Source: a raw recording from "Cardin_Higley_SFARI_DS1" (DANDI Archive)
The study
MeCP2 regulates gene expression; its loss causes Rett syndrome and its excess MECP2 duplication syndrome. Widefield calcium imaging in awake, head-fixed mice compares large-scale neocortical activity in control, MeCP2 knock-down and MeCP2 overexpression animals.

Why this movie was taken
It is one of many recordings, not chosen for what it shows. Male mouse 105, CRISPR control group; no stimulus listed. Dorsal neocortex, both hemispheres from above, possibly rotated or mirrored. GCaMP (470 nm excitation) brightens with pooled activity of many cells per pixel; the authors corrected for blood flow. Left: fluorescence, fixed contrast, gamma 0.7. Right: dF/F against each pixel's clip mean, smoothed, -2.8% (black) to +5.8% (white). Midline and rear-vein changes are likely residual blood signal; mottling is noise. 200 frames, 0 to 59.7 s; 10 Hz raw frames averaged in threes (0.3 s per frame), so faster events blur. Every 4th line used, then enlarged; no motion or bleaching correction by the movie makers. Scale not recorded. Wheel speed (2 s means): about 13 cm/s at 0-4 s, 4 at 4-6 s, 0 from 6 to 52 s, then 11-25 to the end. Face movement index: 30-42 at 0-6 s, 5-23 until 50 s, then 31-46.

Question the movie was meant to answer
How, if at all, does fluorescence across the dorsal neocortex vary over time, between regions and hemispheres, and with running and face movement?

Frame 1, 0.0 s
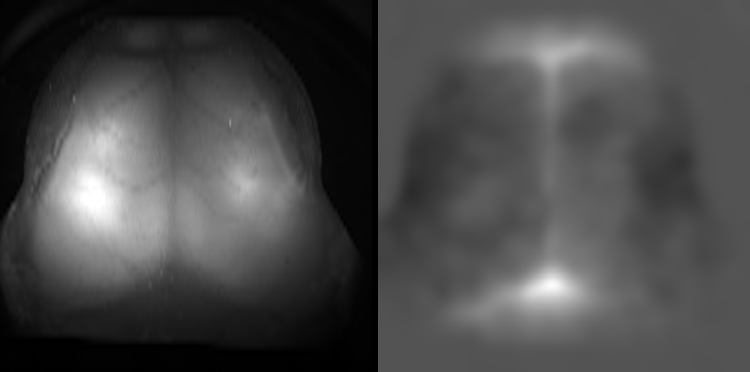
The dorsal neocortex of this awake mouse works as a linked sheet, with frontal motor areas toward the olfactory bulbs (probably the paired small patches at the narrow end), somatosensory areas at mid-length, visual areas behind and retrosplenial cortex along the midline. Spiking and synaptic input raise calcium in the cells, and GCaMP reports this as light pooled from many cell bodies and processes. Callosal axons, thalamic input and brainstem and basal forebrain neuromodulators usually keep the hemispheres coordinated and tie activity to arousal and movement. This control animal provides a baseline for asking how MeCP2 dosage alters that coordination, here across running, a long period of stillness and running again.

The mouse is now running at about 13 cm/s with strong face movement, yet its cortex shows no widespread activation: most of both hemispheres sits near its clip mean, with lateral areas somewhat below it. Running may have begun before the clip, so an onset response could already have faded. The strongest rises follow the midline sinus, its rear confluence and the front margin, so they probably reflect locomotion-related blood changes rather than neurons. The brighter raw fluorescence in one hemisphere more likely reflects uneven GCaMP expression, illumination or window clarity than greater activity.

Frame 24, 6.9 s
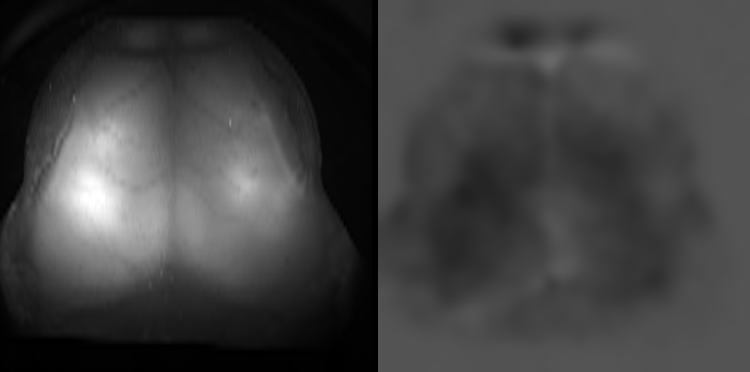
As the mouse slows and stops, its cortex briefly rises and then quiets. Near 4.5 s GCaMP climbs to about 1-1.5% in matching central and medial patches of both hemispheres, then at 4.8-5.1 s in posterolateral cortex, probably visual or association areas, almost only in the hemisphere with brighter raw fluorescence (+1.5% against +0.4% opposite). Face movement is at its highest of this run in the same 2 s, so whisking or orienting, perhaps lateralised, could drive the rise as well as the change of gait. By 6.9 s, with the wheel still and face movement much lower, central and posterior cortex on both sides has fallen about 1% below its clip mean, and the hemisphere that had risen more falls first.

Losing locomotor and sensory drive, along with noradrenergic and cholinergic tone, could quiet both sides. However, a similar broad dip at 2.4 s came during running, so stopping is not the only possible cause; spontaneous slow fluctuation is another. In both dips the posterior midline, probably retrosplenial cortex, stays relatively higher, though the nearby sinus makes this uncertain.

The sinus and rear-vein signal waxes and wanes during running and has nearly gone by 6.9 s, supporting a blood-related origin tied to locomotion. Both probable olfactory bulbs also dip, perhaps through altered sniffing or blood flow.

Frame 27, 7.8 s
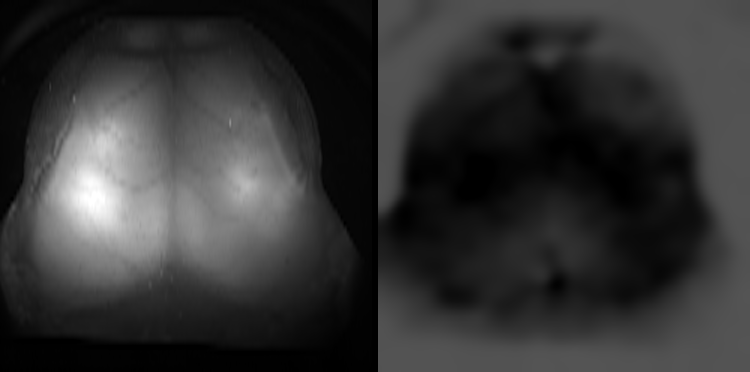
The cortex sinks into a much deeper, bihemispheric quiet within about 0.9 s, while the mouse stands still. The drop strengthens first in the central, probably somatosensory, territory and along the frontal midline, then takes in most frontal and lateral cortex, with parts of a central band reaching the -2.8% display floor by 7.8 s. Loss of shared excitatory drive or arousal-related neuromodulation probably lets many neurons fall silent together, with residual calcium and GCaMP decay smoothing the decline. Wheel movement had already stopped, so a delayed effect of stopping and a spontaneous low-activity phase both remain possible.

The fall is not uniform: posterior medial cortex, probably retrosplenial and adjoining visual areas, stays higher than the central band though it dims too, and one frontal territory is spared more than its opposite partner. The sinus and its rear confluence have now dropped below their means, so blood-related signal may contribute to the depth of this dip.

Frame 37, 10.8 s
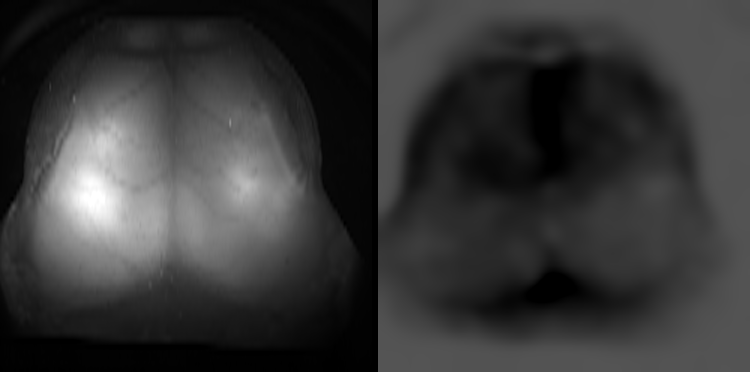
The standing mouse's cortex is fluctuating rather than settling into lasting quiet: the trough at 7.8 s was only one phase. Both hemispheres partly recover until 9.0 s, sink again to an equally deep trough around 10.2 s, about 2% below their mean, then begin to climb by 10.8 s. Troughs about 2.4 s apart, with the wheel still, suggest internally generated swings in shared excitability, as known from quiet wakefulness, with thalamocortical and callosal loops probably synchronising them. Both troughs are deepest in the central, probably limb somatosensory, territory, so a slower depression after running, from lost limb feedback or waning neuromodulation, may lie beneath the swings.

The second recovery is regional. Posterior cortex, probably visual and neighbouring areas, has regained about half its loss on both sides, to roughly 1% below its mean and somewhat higher in one hemisphere, while frontal and central, probably motor and somatosensory, areas stay suppressed. After the first trough it was frontal areas that recovered furthest, so the two territories can uncouple.

The frontal midline and rear confluence deepen from 9.3 s and do not rebound with posterior cortex, suggesting a slower blood-related change, possibly after running.

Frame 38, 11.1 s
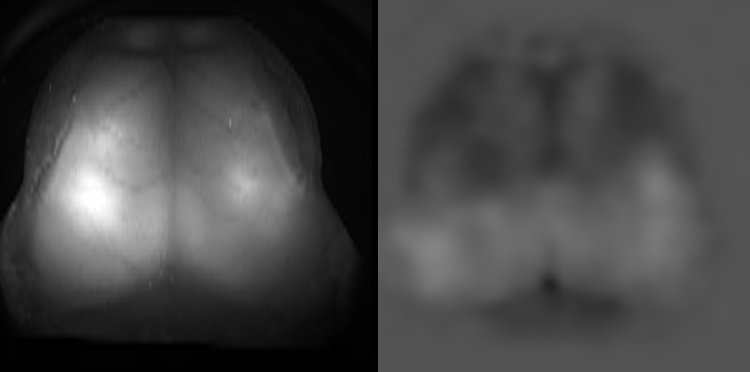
The standing mouse's cortex is now being re-excited broadly, and most strongly at the back. Within 0.3 s, posterior and posterolateral areas on both sides, probably visual and neighbouring association or sensory cortex, go from below their clip mean to clearly above it. Frontal and central areas also rise but stay below theirs, so the front-back difference persists on top of a shared upswing. With the wheel still, a burst of thalamocortical and recurrent drive spreading through callosal links is a plausible cause; a brief arousal or small facial movement could also contribute.

The hemispheres rise together but not as mirror images: one has its strongest patch far back and lateral, while the other's lateral band reaches further forward, perhaps toward barrel cortex.

The frontal midline and rear confluence also recover sharply, which weakens my earlier suggestion of a slow post-running blood change there. A fast residual blood or movement signal may therefore add to the brain-wide part of this rise, but would less easily explain the lateral peaks.

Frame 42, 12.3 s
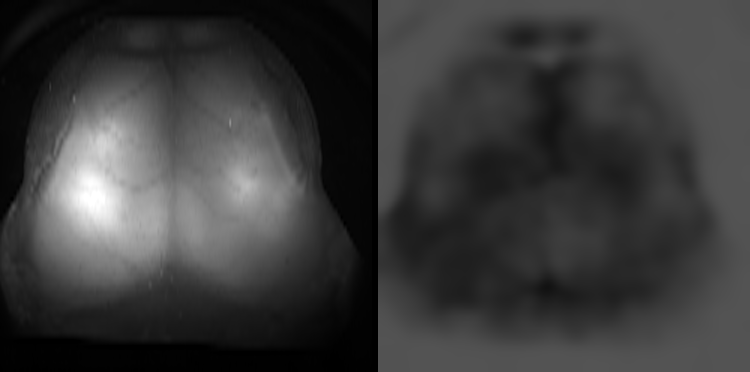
The standing mouse's posterior burst is brief, and the cortex then falls into another shared low. Probable visual and neighbouring areas stay raised at 11.4 s, fading first in the hemisphere whose lateral band had reached further forward, and are near or below their means by 11.7 s. Frontal areas instead creep upward until about 12.0 s, so the front-back contrast dissolves, perhaps because excitability peaks later in front. By 12.3 s both hemispheres have dropped together, and one posterolateral territory, bright at 11.1 s, is now among the lowest. Probable retrosplenial and medial visual cortex again dims less.

Lows near 7.8, 10.2 and now 12.3 s support recurring swings in shared excitability, probably withdrawal of recurrent and thalamic drive, though three dips do not prove a rhythm. The probable olfactory bulbs darken from 11.4 s, before this cortical drop, suggesting separate control by sniffing or blood flow. The frontal midline also darkens sharply at 12.3 s, so residual blood signal may deepen the shared fall.

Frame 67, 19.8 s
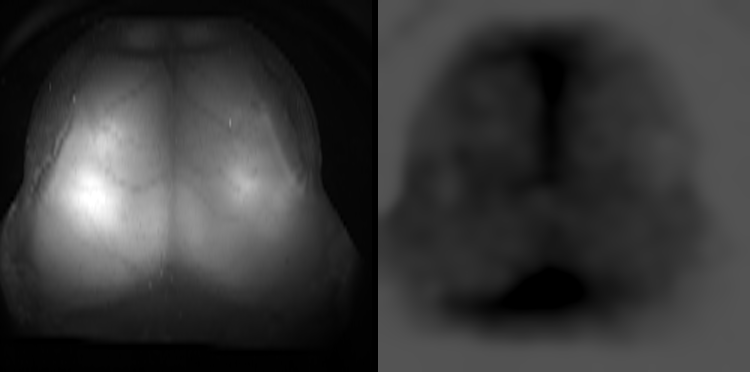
The standing mouse's cortex gives one more brief posterior burst and then keeps swinging between shared lows and near-average activity. The low noted at 12.3 s bottoms at 12.6 s; at 14.1 s posterior and posterolateral areas on both sides, probably visual and neighbouring association cortex, jump to 0.6-0.9% above their means while frontal cortex stays below its own, and by 14.4 s the burst has gone. It repeats the 11.1 s pattern more weakly, so the same posterior network is probably recruited again by a short volley of thalamic and recurrent drive.

Frontal and central areas sink again at 16.2-16.8 s while matching lateral patches, probably barrel or neighbouring somatosensory cortex, and then posterior medial cortex stay nearer their means. Whisking or facial touch could sustain the lateral patches, as could callosally coordinated spontaneous activity. By 18.6 s frontolateral cortex on both sides is slightly above its mean, yet by 19.8 s nearly the whole sheet has dropped by over 1%, including the previously spared posterior medial areas. Such breadth suggests a shared loss of excitatory or arousal drive.

The rear confluence and frontal midline stay low even when cortex recovers, and deepen again at 19.8 s. This revives the slow post-running blood change I had doubted, with faster fluctuations on top; residual blood signal may exaggerate the latest drop.

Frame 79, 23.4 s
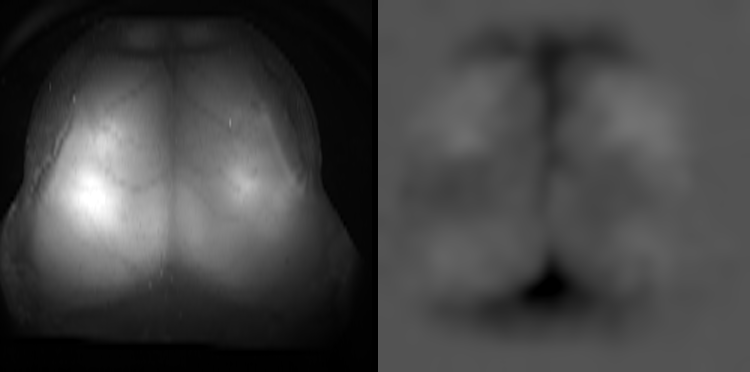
The standing mouse's frontal cortex now swings most strongly, rising and falling together on both sides. After the 19.8 s low, matching frontolateral territories, probably motor and neighbouring anterior somatosensory cortex, rise above their means by 21.0 s. Within 0.6 s most of the sheet drops again, and at 22.2 s the same frontal areas are among the lowest while posterior medial cortex dims less. They recover through 22.8 s and are raised again at 23.4 s, joined by weaker bilateral posterior patches, probably visual or association cortex, with a lower central band between them.

The bilateral match points to callosally and thalamically shared excitation, followed by withdrawal of that drive. Small whisker, jaw or postural movements could recruit these areas without turning the wheel, but spontaneous bursts fit equally well. Where the 11.1 s burst favoured posterior cortex, these favour frontal, so the shared swings do not always peak in the same network.

The rear confluence and frontal midline stay low even at these peaks, consistent with a slower blood-related component beneath the faster cortical changes.

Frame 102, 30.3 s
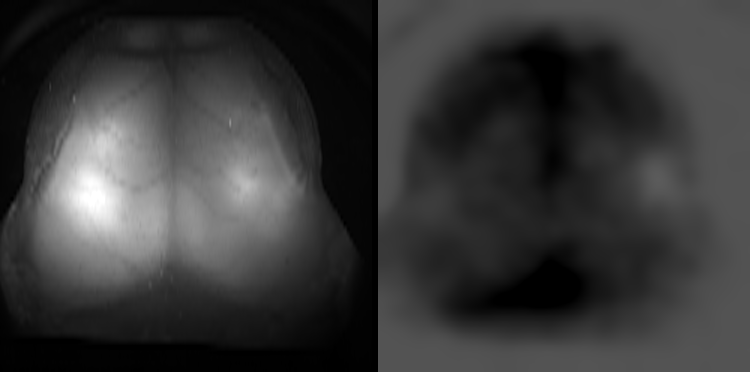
The standing mouse's cortex sends a wave of activity from back to front over about 1.5 s, then sinks into a deep shared low. After a broad dip at 24.3-24.6 s, posterior and posterolateral territories on both sides, probably visual and association cortex, rise to 1.3-1.9% above their means at 25.2-25.5 s, more strongly in the hemisphere with brighter raw fluorescence, while frontal areas stay low. The activity then moves forward: central, probably somatosensory, cortex peaks at about 26.1 s, and frontolateral, probably motor, areas join at 26.7 s as posterior cortex fades. By 27.6 s nearly the whole sheet sits modestly above its mean. Long-range cortical and thalamic connections could relay excitation along this path, and callosal links would keep the sides together. Face movement is relatively raised for stillness from 24 to 28 s, so whisking or facial touch may have started or prolonged the episode.

The cortex then sinks through 29.1 s to about -1.4% on average at 30.3 s. One lateral patch, probably barrel or neighbouring somatosensory cortex, stays near its mean, well above the darkened cortex around it, with only a faint counterpart opposite. Lateralised whisker input or local recurrent firing could sustain it against the shared withdrawal of drive.

The frontal midline recovers by 26.4-27.6 s and darkens again with the cortex, so a steady post-running blood change cannot be the whole explanation; fluctuating residual blood signal may deepen this low.

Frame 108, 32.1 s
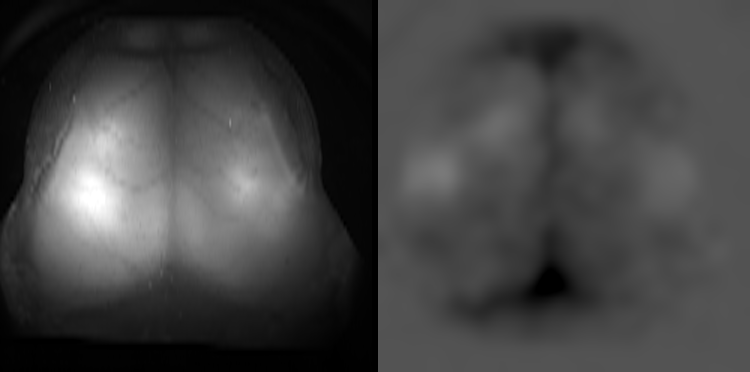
The standing mouse's cortex climbs out of its deep low in two steps, and the lateral focus changes hemisphere. The raised lateral patch, probably barrel or neighbouring somatosensory cortex, fades by 30.9 s while its counterpart opposite emerges, so whatever sustained it was brief. Most of the sheet recovers toward its mean by 31.2 s and sags mildly through 31.8 s, with the new lateral patch staying relatively high.

At 32.1 s both lateral patches rise above their means together with paired frontomedial patches, more strongly on the newly favoured side. In mice, whisker somatosensory and motor cortex are reciprocally connected and often active together, so this pattern probably reflects a sensorimotor network recruited within each hemisphere and linked across the callosum. A small whisking bout or a spontaneous burst could start it; the wheel is still.

The rear confluence and frontal midline recover only partly, so residual blood signal poorly explains these separate cortical patches.

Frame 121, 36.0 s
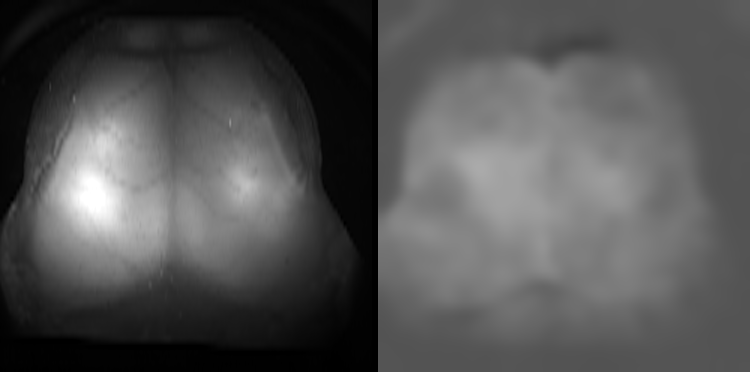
The standing mouse's cortex moves from local sensorimotor activity to its broadest strong activation so far. Until 34.8 s most of the sheet stays near or below its clip mean, while the lateral patches, probably barrel or neighbouring somatosensory cortex, persist weakly and trade dominance between hemispheres, so the 32.1 s side preference was fleeting. Posterior cortex edges up by 35.4 s; within the next 0.6 s GCaMP rises across both hemispheres, most in paired central-medial areas, perhaps trunk and limb somatosensory with adjoining motor cortex.

The previously favoured lateral patches now rise least, so this is not simply their network growing. A shared thalamocortical or arousal-related drive, or a postural shift without stepping, could recruit body-related cortex; facial movement is low on average, but a brief twitch could be missed.

The rear confluence jumps back close to its mean simultaneously, so a residual blood or movement signal probably adds to the global rise; the regional differences are better evidence of neural activity.

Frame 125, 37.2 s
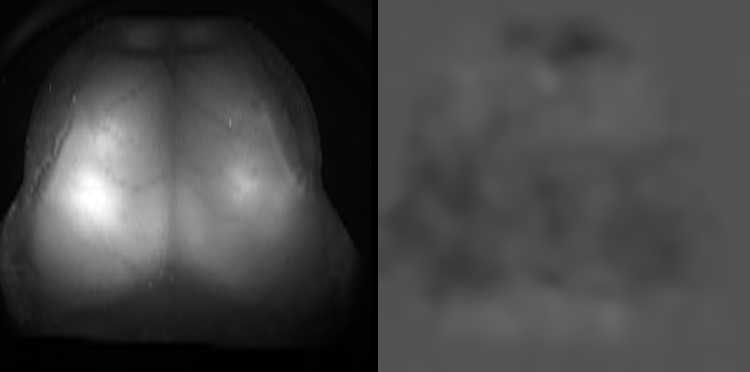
The standing mouse's cortex peaks and then switches off within about a second, so this broad activation is a transient burst, not a lasting change of state. At 36.3 s GCaMP climbs further and the activity spreads backward: paired central foci, probably limb somatosensory cortex, are joined by posterolateral territories on both sides, probably visual or association cortex, while frontal and far-lateral areas rise less. Recurrent and callosal excitation probably carries the burst to these areas, though a brief arousal or postural twitch could have started it.

By 36.6 s the foci are flattening, and by 36.9 s most of the sheet is near its mean. At 37.2 s posterior and lateral cortex lies mildly below it, while frontal cortex stays near its own. Inhibition, synaptic fatigue or loss of thalamic drive could end the firing, with calcium clearance and GCaMP decay shaping the fall.

The rear confluence rises with the burst, to about +2% at 36.3 s, and lingers at over +1% at 36.9 s before returning to its mean by 37.2 s. A fast blood-related signal therefore probably adds to the burst near the posterior midline, but it cannot by itself explain the separate central and posterolateral foci.

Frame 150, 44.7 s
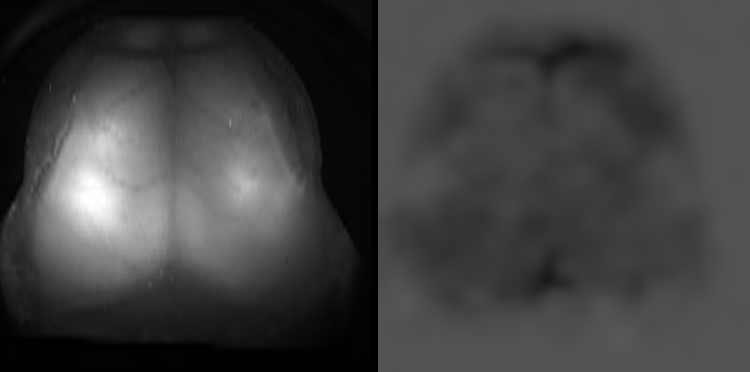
The standing mouse's cortex returns to a frontally biased mode after its broad burst, then loses activity across the sheet. Paired frontolateral territories, probably motor and anterior somatosensory cortex, light up three times, near 38.1-38.4, 40.5-40.8 and 43.8 s, each reaching about 1% or more above their means while central and posterior cortex stays near or below its own. Between these bouts the contrast flattens (39.3-39.6 s) or persists weakly, mainly on one side and then the other (42.3-43.2 s). The last bout ends abruptly: frontolateral cortex falls from about +1% to -1% between 43.8 and 44.7 s and is then among the lowest, while matching lateral patches, probably barrel or neighbouring somatosensory cortex, stay nearer their means.

This resembles the 21-23.4 s swings, so the resting cortex revisits a network rather than activating areas at random. Shared thalamic and callosal excitation probably recruits both sides, and its withdrawal could silence them. Face movement is low on average, but small jaw or whisker movements remain possible triggers. Bouts 2.4 and 3.3 s apart do not establish a rhythm.

The rear confluence and front margin darken by 39.6 s and stay dark even when frontal cortex rises, again suggesting a slower blood-related component that may deepen the final low.

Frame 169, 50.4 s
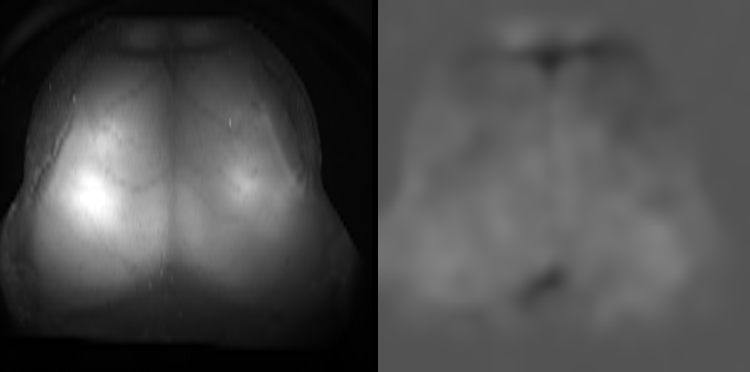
The standing mouse's cortex passes through one more shared swing, then reactivates from the back as face movement picks up, before the wheel turns. Both hemispheres recover to slightly above their means by 46.5 s. By 47.4 s posterior cortex has sunk while frontolateral territories, probably motor and anterior somatosensory, stay raised, and by 49.5 s the whole sheet is low, most deeply behind.

Within 0.9 s this reverses: at 50.4 s central and posterior areas on both sides, probably somatosensory, visual and association cortex, stand above their means, while frontal areas stay near or below theirs. The face index rises from about 50 s, so whisking and an arousal-related cholinergic or noradrenergic surge could drive this, as known before running onset in mice. But the posterior burst at 11.1 s looked similar without running, and 2 s behavioural means cannot fix the order.

The probable olfactory bulbs brighten too, perhaps through sniffing. The midline between the hemispheres also brightens, so blood or movement signal may contribute, although the rear confluence stays dark.

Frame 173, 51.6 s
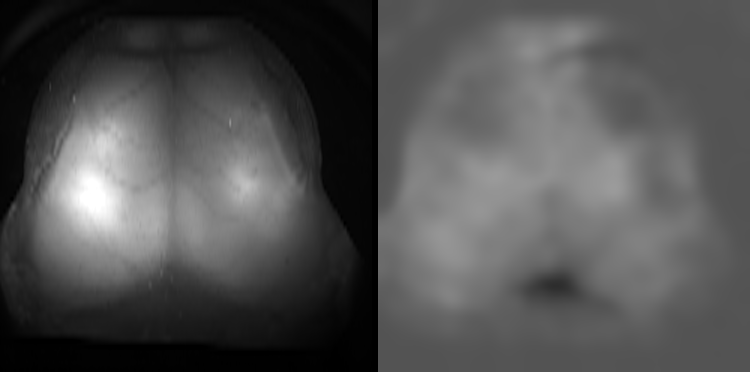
The standing mouse's cortex builds from a posterior burst into a broad activation just before the wheel turns, with face movement already strong. Central territories on both sides, probably limb and trunk somatosensory cortex, strengthen by 51.0 s while frontolateral areas, probably motor, sink below their means. After a slight sag at 51.3 s, GCaMP rises across most of the sheet at 51.6 s. Paired central foci and medial frontal cortex, perhaps secondary motor, now join in, while the frontolateral areas recover only partly.

Whisking and postural adjustment could send sensory and motor-copy signals to body cortex, while cholinergic and noradrenergic arousal raises excitability widely. Medial frontal recruitment could reflect preparation to run, but the 36 s burst was similarly broad without running.

The midline brightening noted at 50.4 s was brief: the sinus darkens by 50.7-51.0 s as central cortex rises, and the rear confluence stays low, so blood signal poorly explains the paired foci. The front margin's sudden recovery at 51.6 s could, however, add to the frontal rise.

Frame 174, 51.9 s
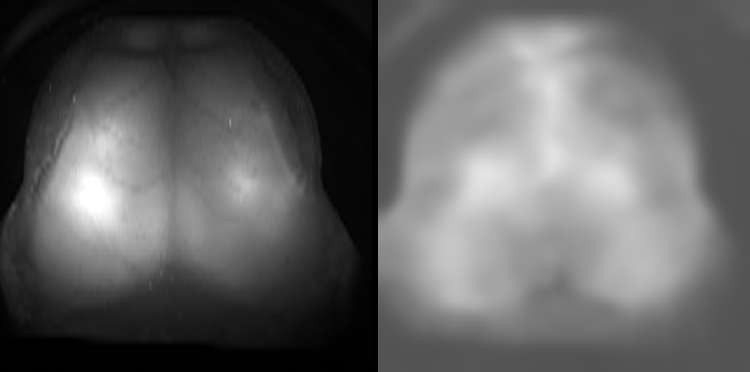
The mouse's cortex surges into strong, bihemispheric activation as it goes from standing to running: within 0.3 s GCaMP rises above its clip mean over nearly the whole sheet, and the paired central foci, probably limb somatosensory cortex, roughly double their rise to nearly +5%. The foci are now closely matched across the midline, as expected if both sides receive limb feedback, motor-copy signals and callosal excitation. Posterolateral territories, probably visual and association cortex, also strengthen, while frontolateral motor areas finally exceed their means but reach the lowest level. In other mice, noradrenergic and cholinergic axons in cortex both become more active before walking begins (PMC5105162), so these transmitters probably raise excitability across all areas here.

Posterior medial cortex, probably retrosplenial and adjoining visual areas, adds less than the central foci, about 1.5%, as do far-lateral areas, so the surge is graded around limb cortex rather than uniform.

The frontal midline brightens as strongly as the foci and the rear confluence goes from below its mean to slightly above it, so a blood-related signal probably inflates the global rise. The 2 s wheel means cannot show whether activation preceded the first step.

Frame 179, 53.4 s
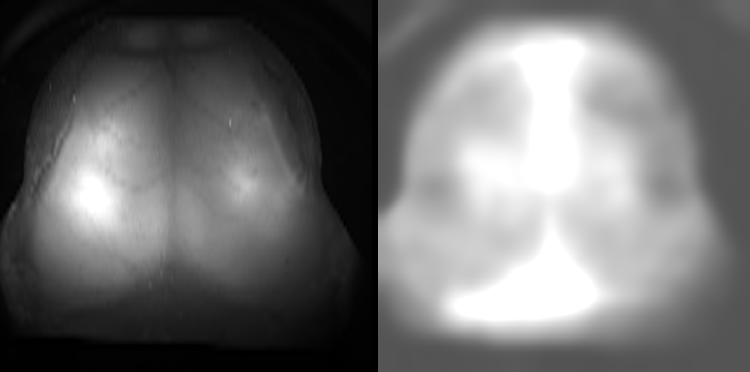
The running mouse's cortex sustains its activation, while a large vascular response appears to develop on top. Across 52.2-52.5 s the paired central foci, probably limb somatosensory cortex, hold near +5% and posterolateral territories near +4%. Posterolateral cortex then sags by 52.8 s while the foci persist, as expected if stepping keeps supplying limb feedback and motor-copy signals, with neuromodulatory arousal behind them. Unlike the 36 s burst, this activation outlasts a second. Frontolateral and far-lateral areas, probably motor and barrel cortex, rise least but remain clearly above their means.

The frontal midline has been bright since the surge. The rear confluence instead flickers, nearing +3% at 52.2 s, sagging below the surrounding cortex by 52.8 s, then leaping past the display maximum by 53.4 s, when cortex near the midline brightens too. This repeats the running pattern at the start. Brain outlines and vessels stay in place, so sideways brain motion is unlikely; changing blood in the large veins, imperfectly corrected, fits better than neural firing. In other mice, locomotion quickly lowers haemoglobin in veins draining to the sagittal sinus (PMC11931294), which would absorb less light. The rise in neighbouring cortex, including probable retrosplenial areas, is therefore hard to attribute to neurons.

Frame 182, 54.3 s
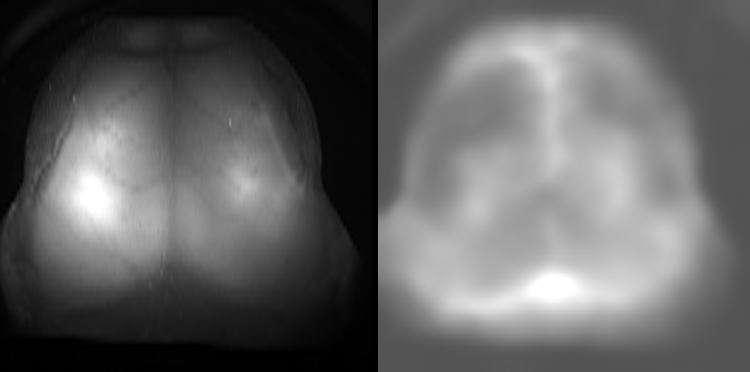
The running mouse's cortex stays activated above its clip mean, but a signal shared with the vessels falls away abruptly, leaving a clearer cortical pattern. At 53.7 s the central focus, probably limb somatosensory cortex, remains strong in the hemisphere with brighter raw fluorescence while its opposite partner weakens. The balance then reverses: at 54.3 s the opposite focus is the stronger, about +3.8% against +3.0%. Uneven limb loading or a turn of the body could bias sensory feedback first to one side and then to the other.

Posterior cortex brightens at 54.0 s as the sinus and rear confluence expand again; within 0.3 s both shrink sharply and the whole sheet drops by about a third. The remaining foci and posterolateral cortex stay well raised, while frontolateral, probably motor, areas are much less so. Continued limb feedback and arousal probably sustain this pattern.

So fast a collapse, together with the sinus, is quicker than a slow venous refill would suggest. Vessels and brain outlines do not move, so a rapid pressure or blood-volume shift in the large veins is likelier than brain motion, and it probably inflated the cortical rise.

